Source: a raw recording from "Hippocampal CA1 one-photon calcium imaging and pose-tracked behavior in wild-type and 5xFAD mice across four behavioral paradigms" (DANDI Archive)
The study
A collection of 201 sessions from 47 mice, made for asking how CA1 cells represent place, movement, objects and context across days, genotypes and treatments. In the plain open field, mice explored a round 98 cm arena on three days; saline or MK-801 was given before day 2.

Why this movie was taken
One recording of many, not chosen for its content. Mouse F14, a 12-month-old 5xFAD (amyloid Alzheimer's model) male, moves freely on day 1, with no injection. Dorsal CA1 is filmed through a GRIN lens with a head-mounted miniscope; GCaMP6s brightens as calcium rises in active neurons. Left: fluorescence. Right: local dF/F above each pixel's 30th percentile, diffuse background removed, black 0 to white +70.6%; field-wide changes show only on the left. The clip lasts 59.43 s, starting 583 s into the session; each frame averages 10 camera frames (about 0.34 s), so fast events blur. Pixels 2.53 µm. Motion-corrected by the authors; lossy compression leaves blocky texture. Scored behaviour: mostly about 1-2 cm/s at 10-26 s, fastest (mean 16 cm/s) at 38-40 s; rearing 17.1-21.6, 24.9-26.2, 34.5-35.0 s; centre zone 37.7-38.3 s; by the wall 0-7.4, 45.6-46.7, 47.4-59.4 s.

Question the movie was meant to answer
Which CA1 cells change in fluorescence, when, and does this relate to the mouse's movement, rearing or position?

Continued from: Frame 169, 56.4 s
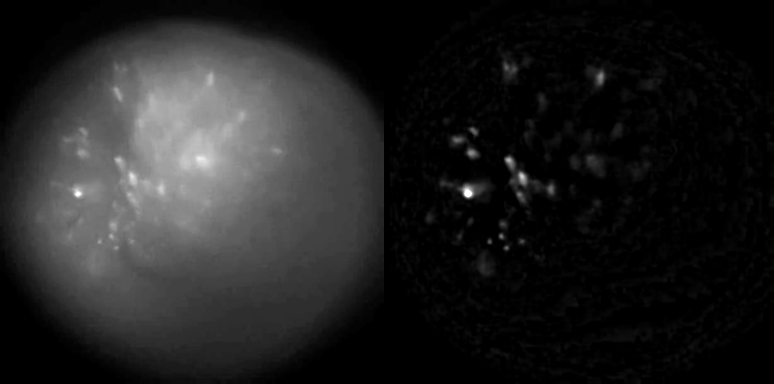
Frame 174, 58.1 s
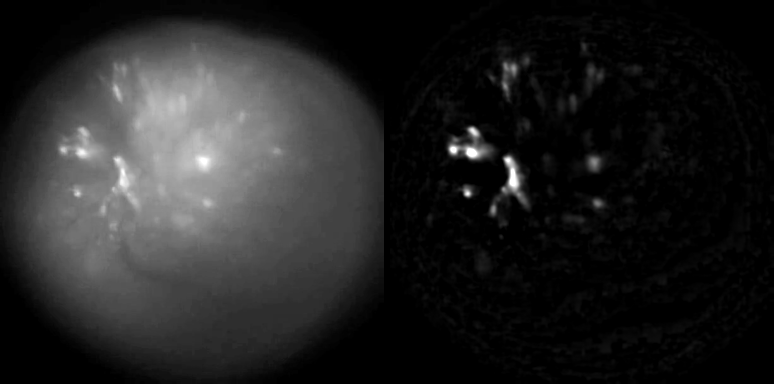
The clustered CA1 ensemble fires again about four seconds after its last surge. Until 57.4 s the vessel-side somata and the small lower group keep clearing calcium. The outer-edge cell stays bright longer, then drops at 58.1 s with its flanking streaks almost gone, so its bursting has probably stopped.

Recruitment is stepwise. One cell of the upper outer group gains from 57.1 s, a central soma and a small cell below it stand out by 57.8 s, and at 58.1 s three cells of the upper outer group and the vessel-side somata jump to near saturation. The vessel-side signal merges into a forked shape resembling the earlier surge, whose lower arms are probably dendrites loading calcium, or adjoining cells. This recurrence supports shared input or released inhibition acting on a partly common set of cells.

Streaked upper signals suggest a focus shift contributes at 58.1 s, but the outer-edge cell's opposite change argues against that alone. Wall contact is unchanged and no rear is scored.

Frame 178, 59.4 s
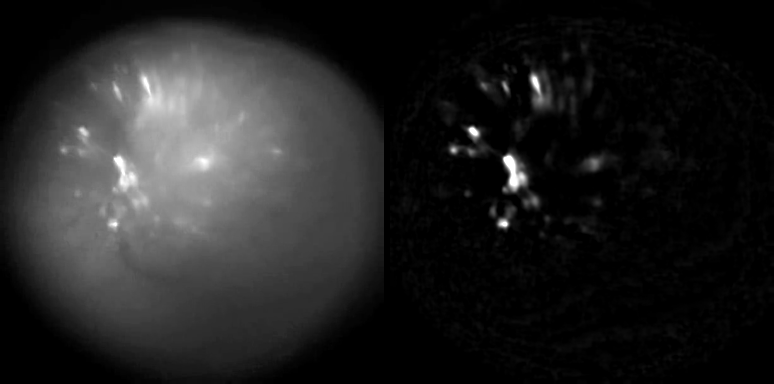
The recurring CA1 ensemble keeps firing to the end of the clip, but its membership shifts from frame to frame. The vessel-side somata stay near saturation for over a second and broaden from 59.1 s as neighbours beside and below them light up, probably through continued spiking plus new recruitment. The right arm of the earlier fork now gives way to rounded spots, so it may have been partly adjoining somata rather than one dendrite.

The upper outer group splits. Its lower inner member and haze fade while its upper member stays bright, and a faint strand toward the vessel-side cells appears, perhaps a dendrite. The outer-edge cell finishes clearing calcium. The central soma peaks at 58.4-59.1 s with a transient tail, then dims. An elongated upper cell builds from 58.8 s and a small lower soma appears at 59.1 s; both are brightest at 59.4 s.

With these changes the population returns to its opening state: the vessel-side somata, upper outer cell, elongated upper cell and central soma were all active at 0.0 s, and across about 100 sites the pattern correlates with the first frame at 0.83-0.85, its closest match outside the opening seconds. The mouse is at the wall both times, so a revisited place is possible, but without the path a recurring network state or a shared focus remains equally open. Neither wall contact nor rearing alone controls the turnover of this minute.

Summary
CA1 pyramidal neurons fire in sparse, changing groups, and GCaMP6s turns each burst into a quick rise followed by slower decay as calcium is cleared, typically halving in about a second. At 0.0 s a vessel-side cluster, an upper outer pair, an elongated upper cell and an isolated central cell are active. They fade as other cells join by 2.7 s, and a lull follows at about 4 s. Single strong bursts then alternate with small groups, including during slow movement (16.8 s, weak local signals). Surges and lulls accompany the 17.1-21.6 s rear, the strongest just as it ends, and bursts continue through landing at 26.2 s. One upper cell stays bright from 26.5 s for nearly ten seconds, has dropped by 37.9 s, and fires again, briefly, at 47.3 s. Cells turn over during the fastest run (38-40 s) before a weak phase at 43.0 s. During late wall contact, lower cells fire at 50.7 s, clustered surges follow at 54.4 and 58.1 s, and much of the opening pattern has returned by 59.4 s. Most of the field shows little local activity throughout.

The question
Partly. The movie clearly shows which cells change and approximately when: compare 0.0, 16.8, 27.5, 50.7 and 59.4 s. The clearest link to behaviour is a graded one with speed: diffuse fluorescence across the field rises and falls with running (rank correlation 0.7-0.9 over 2 s bins, about 5% higher at 7 cm/s or more than at 2 cm/s or less), even where no cells are seen, and this also holds, more weakly in places, in a saline-day clip of this mouse and a wild-type clip. Neuropil input is one explanation; blood flow, tissue displacement or light from deeper cells are others. Local cell signals follow speed only loosely (0.4), and cells also fire during slow movement, so running is not required. Surges occur during or just after rears (17.8, 21.8, 26.5, 35.6 s), but also without them (54.4, 58.1 s). Similar sets appear at the wall at 0.0 and 59.4 s, yet a different set fires there at 50.7 s, so wall contact alone is insufficient; a particular wall location remains possible. Without the path, repeat visits or a matched control, place coding and an effect of genotype cannot be tested. Focus shifts and frame averaging blur some events.

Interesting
First, the opening ensemble reappears nearly a minute later: the pattern at 59.1 s correlates with the first frame at 0.85, above every one of 2,000 shuffles in which each cell's trace was shifted independently (maximum 0.74). Those shuffles show that the group recurs together, not why. It could represent one place, a recurring network state, or in part the same focus. Confidence is high in the recurrence, low in its cause. Compare positions and test reactivation across the session.

Second, diffuse central fluorescence is brighter at 0.0 and 59.4 s than at 16.8 and 50.7 s by about 5-7%, so it tends to rise together with local firing (correlation 0.65) and with speed rather than separating from it. Confidence is moderate in the association, low in its origin. Check calcium-independent fluorescence, head acceleration and the lag to running across the session.

Third, one upper cell stayed bright for nearly ten seconds, then stopped, and later fired a short event that decayed normally. That favours lingering in a place field or repeated bursting over impaired calcium clearance. Events lasting 13-20 s also occur in two wild-type clips, so the length alone is no sign of disease. Confidence is moderate in the duration, low in the mechanism. Compare event durations between littermates matched for position and speed, and map plaque distance afterwards.

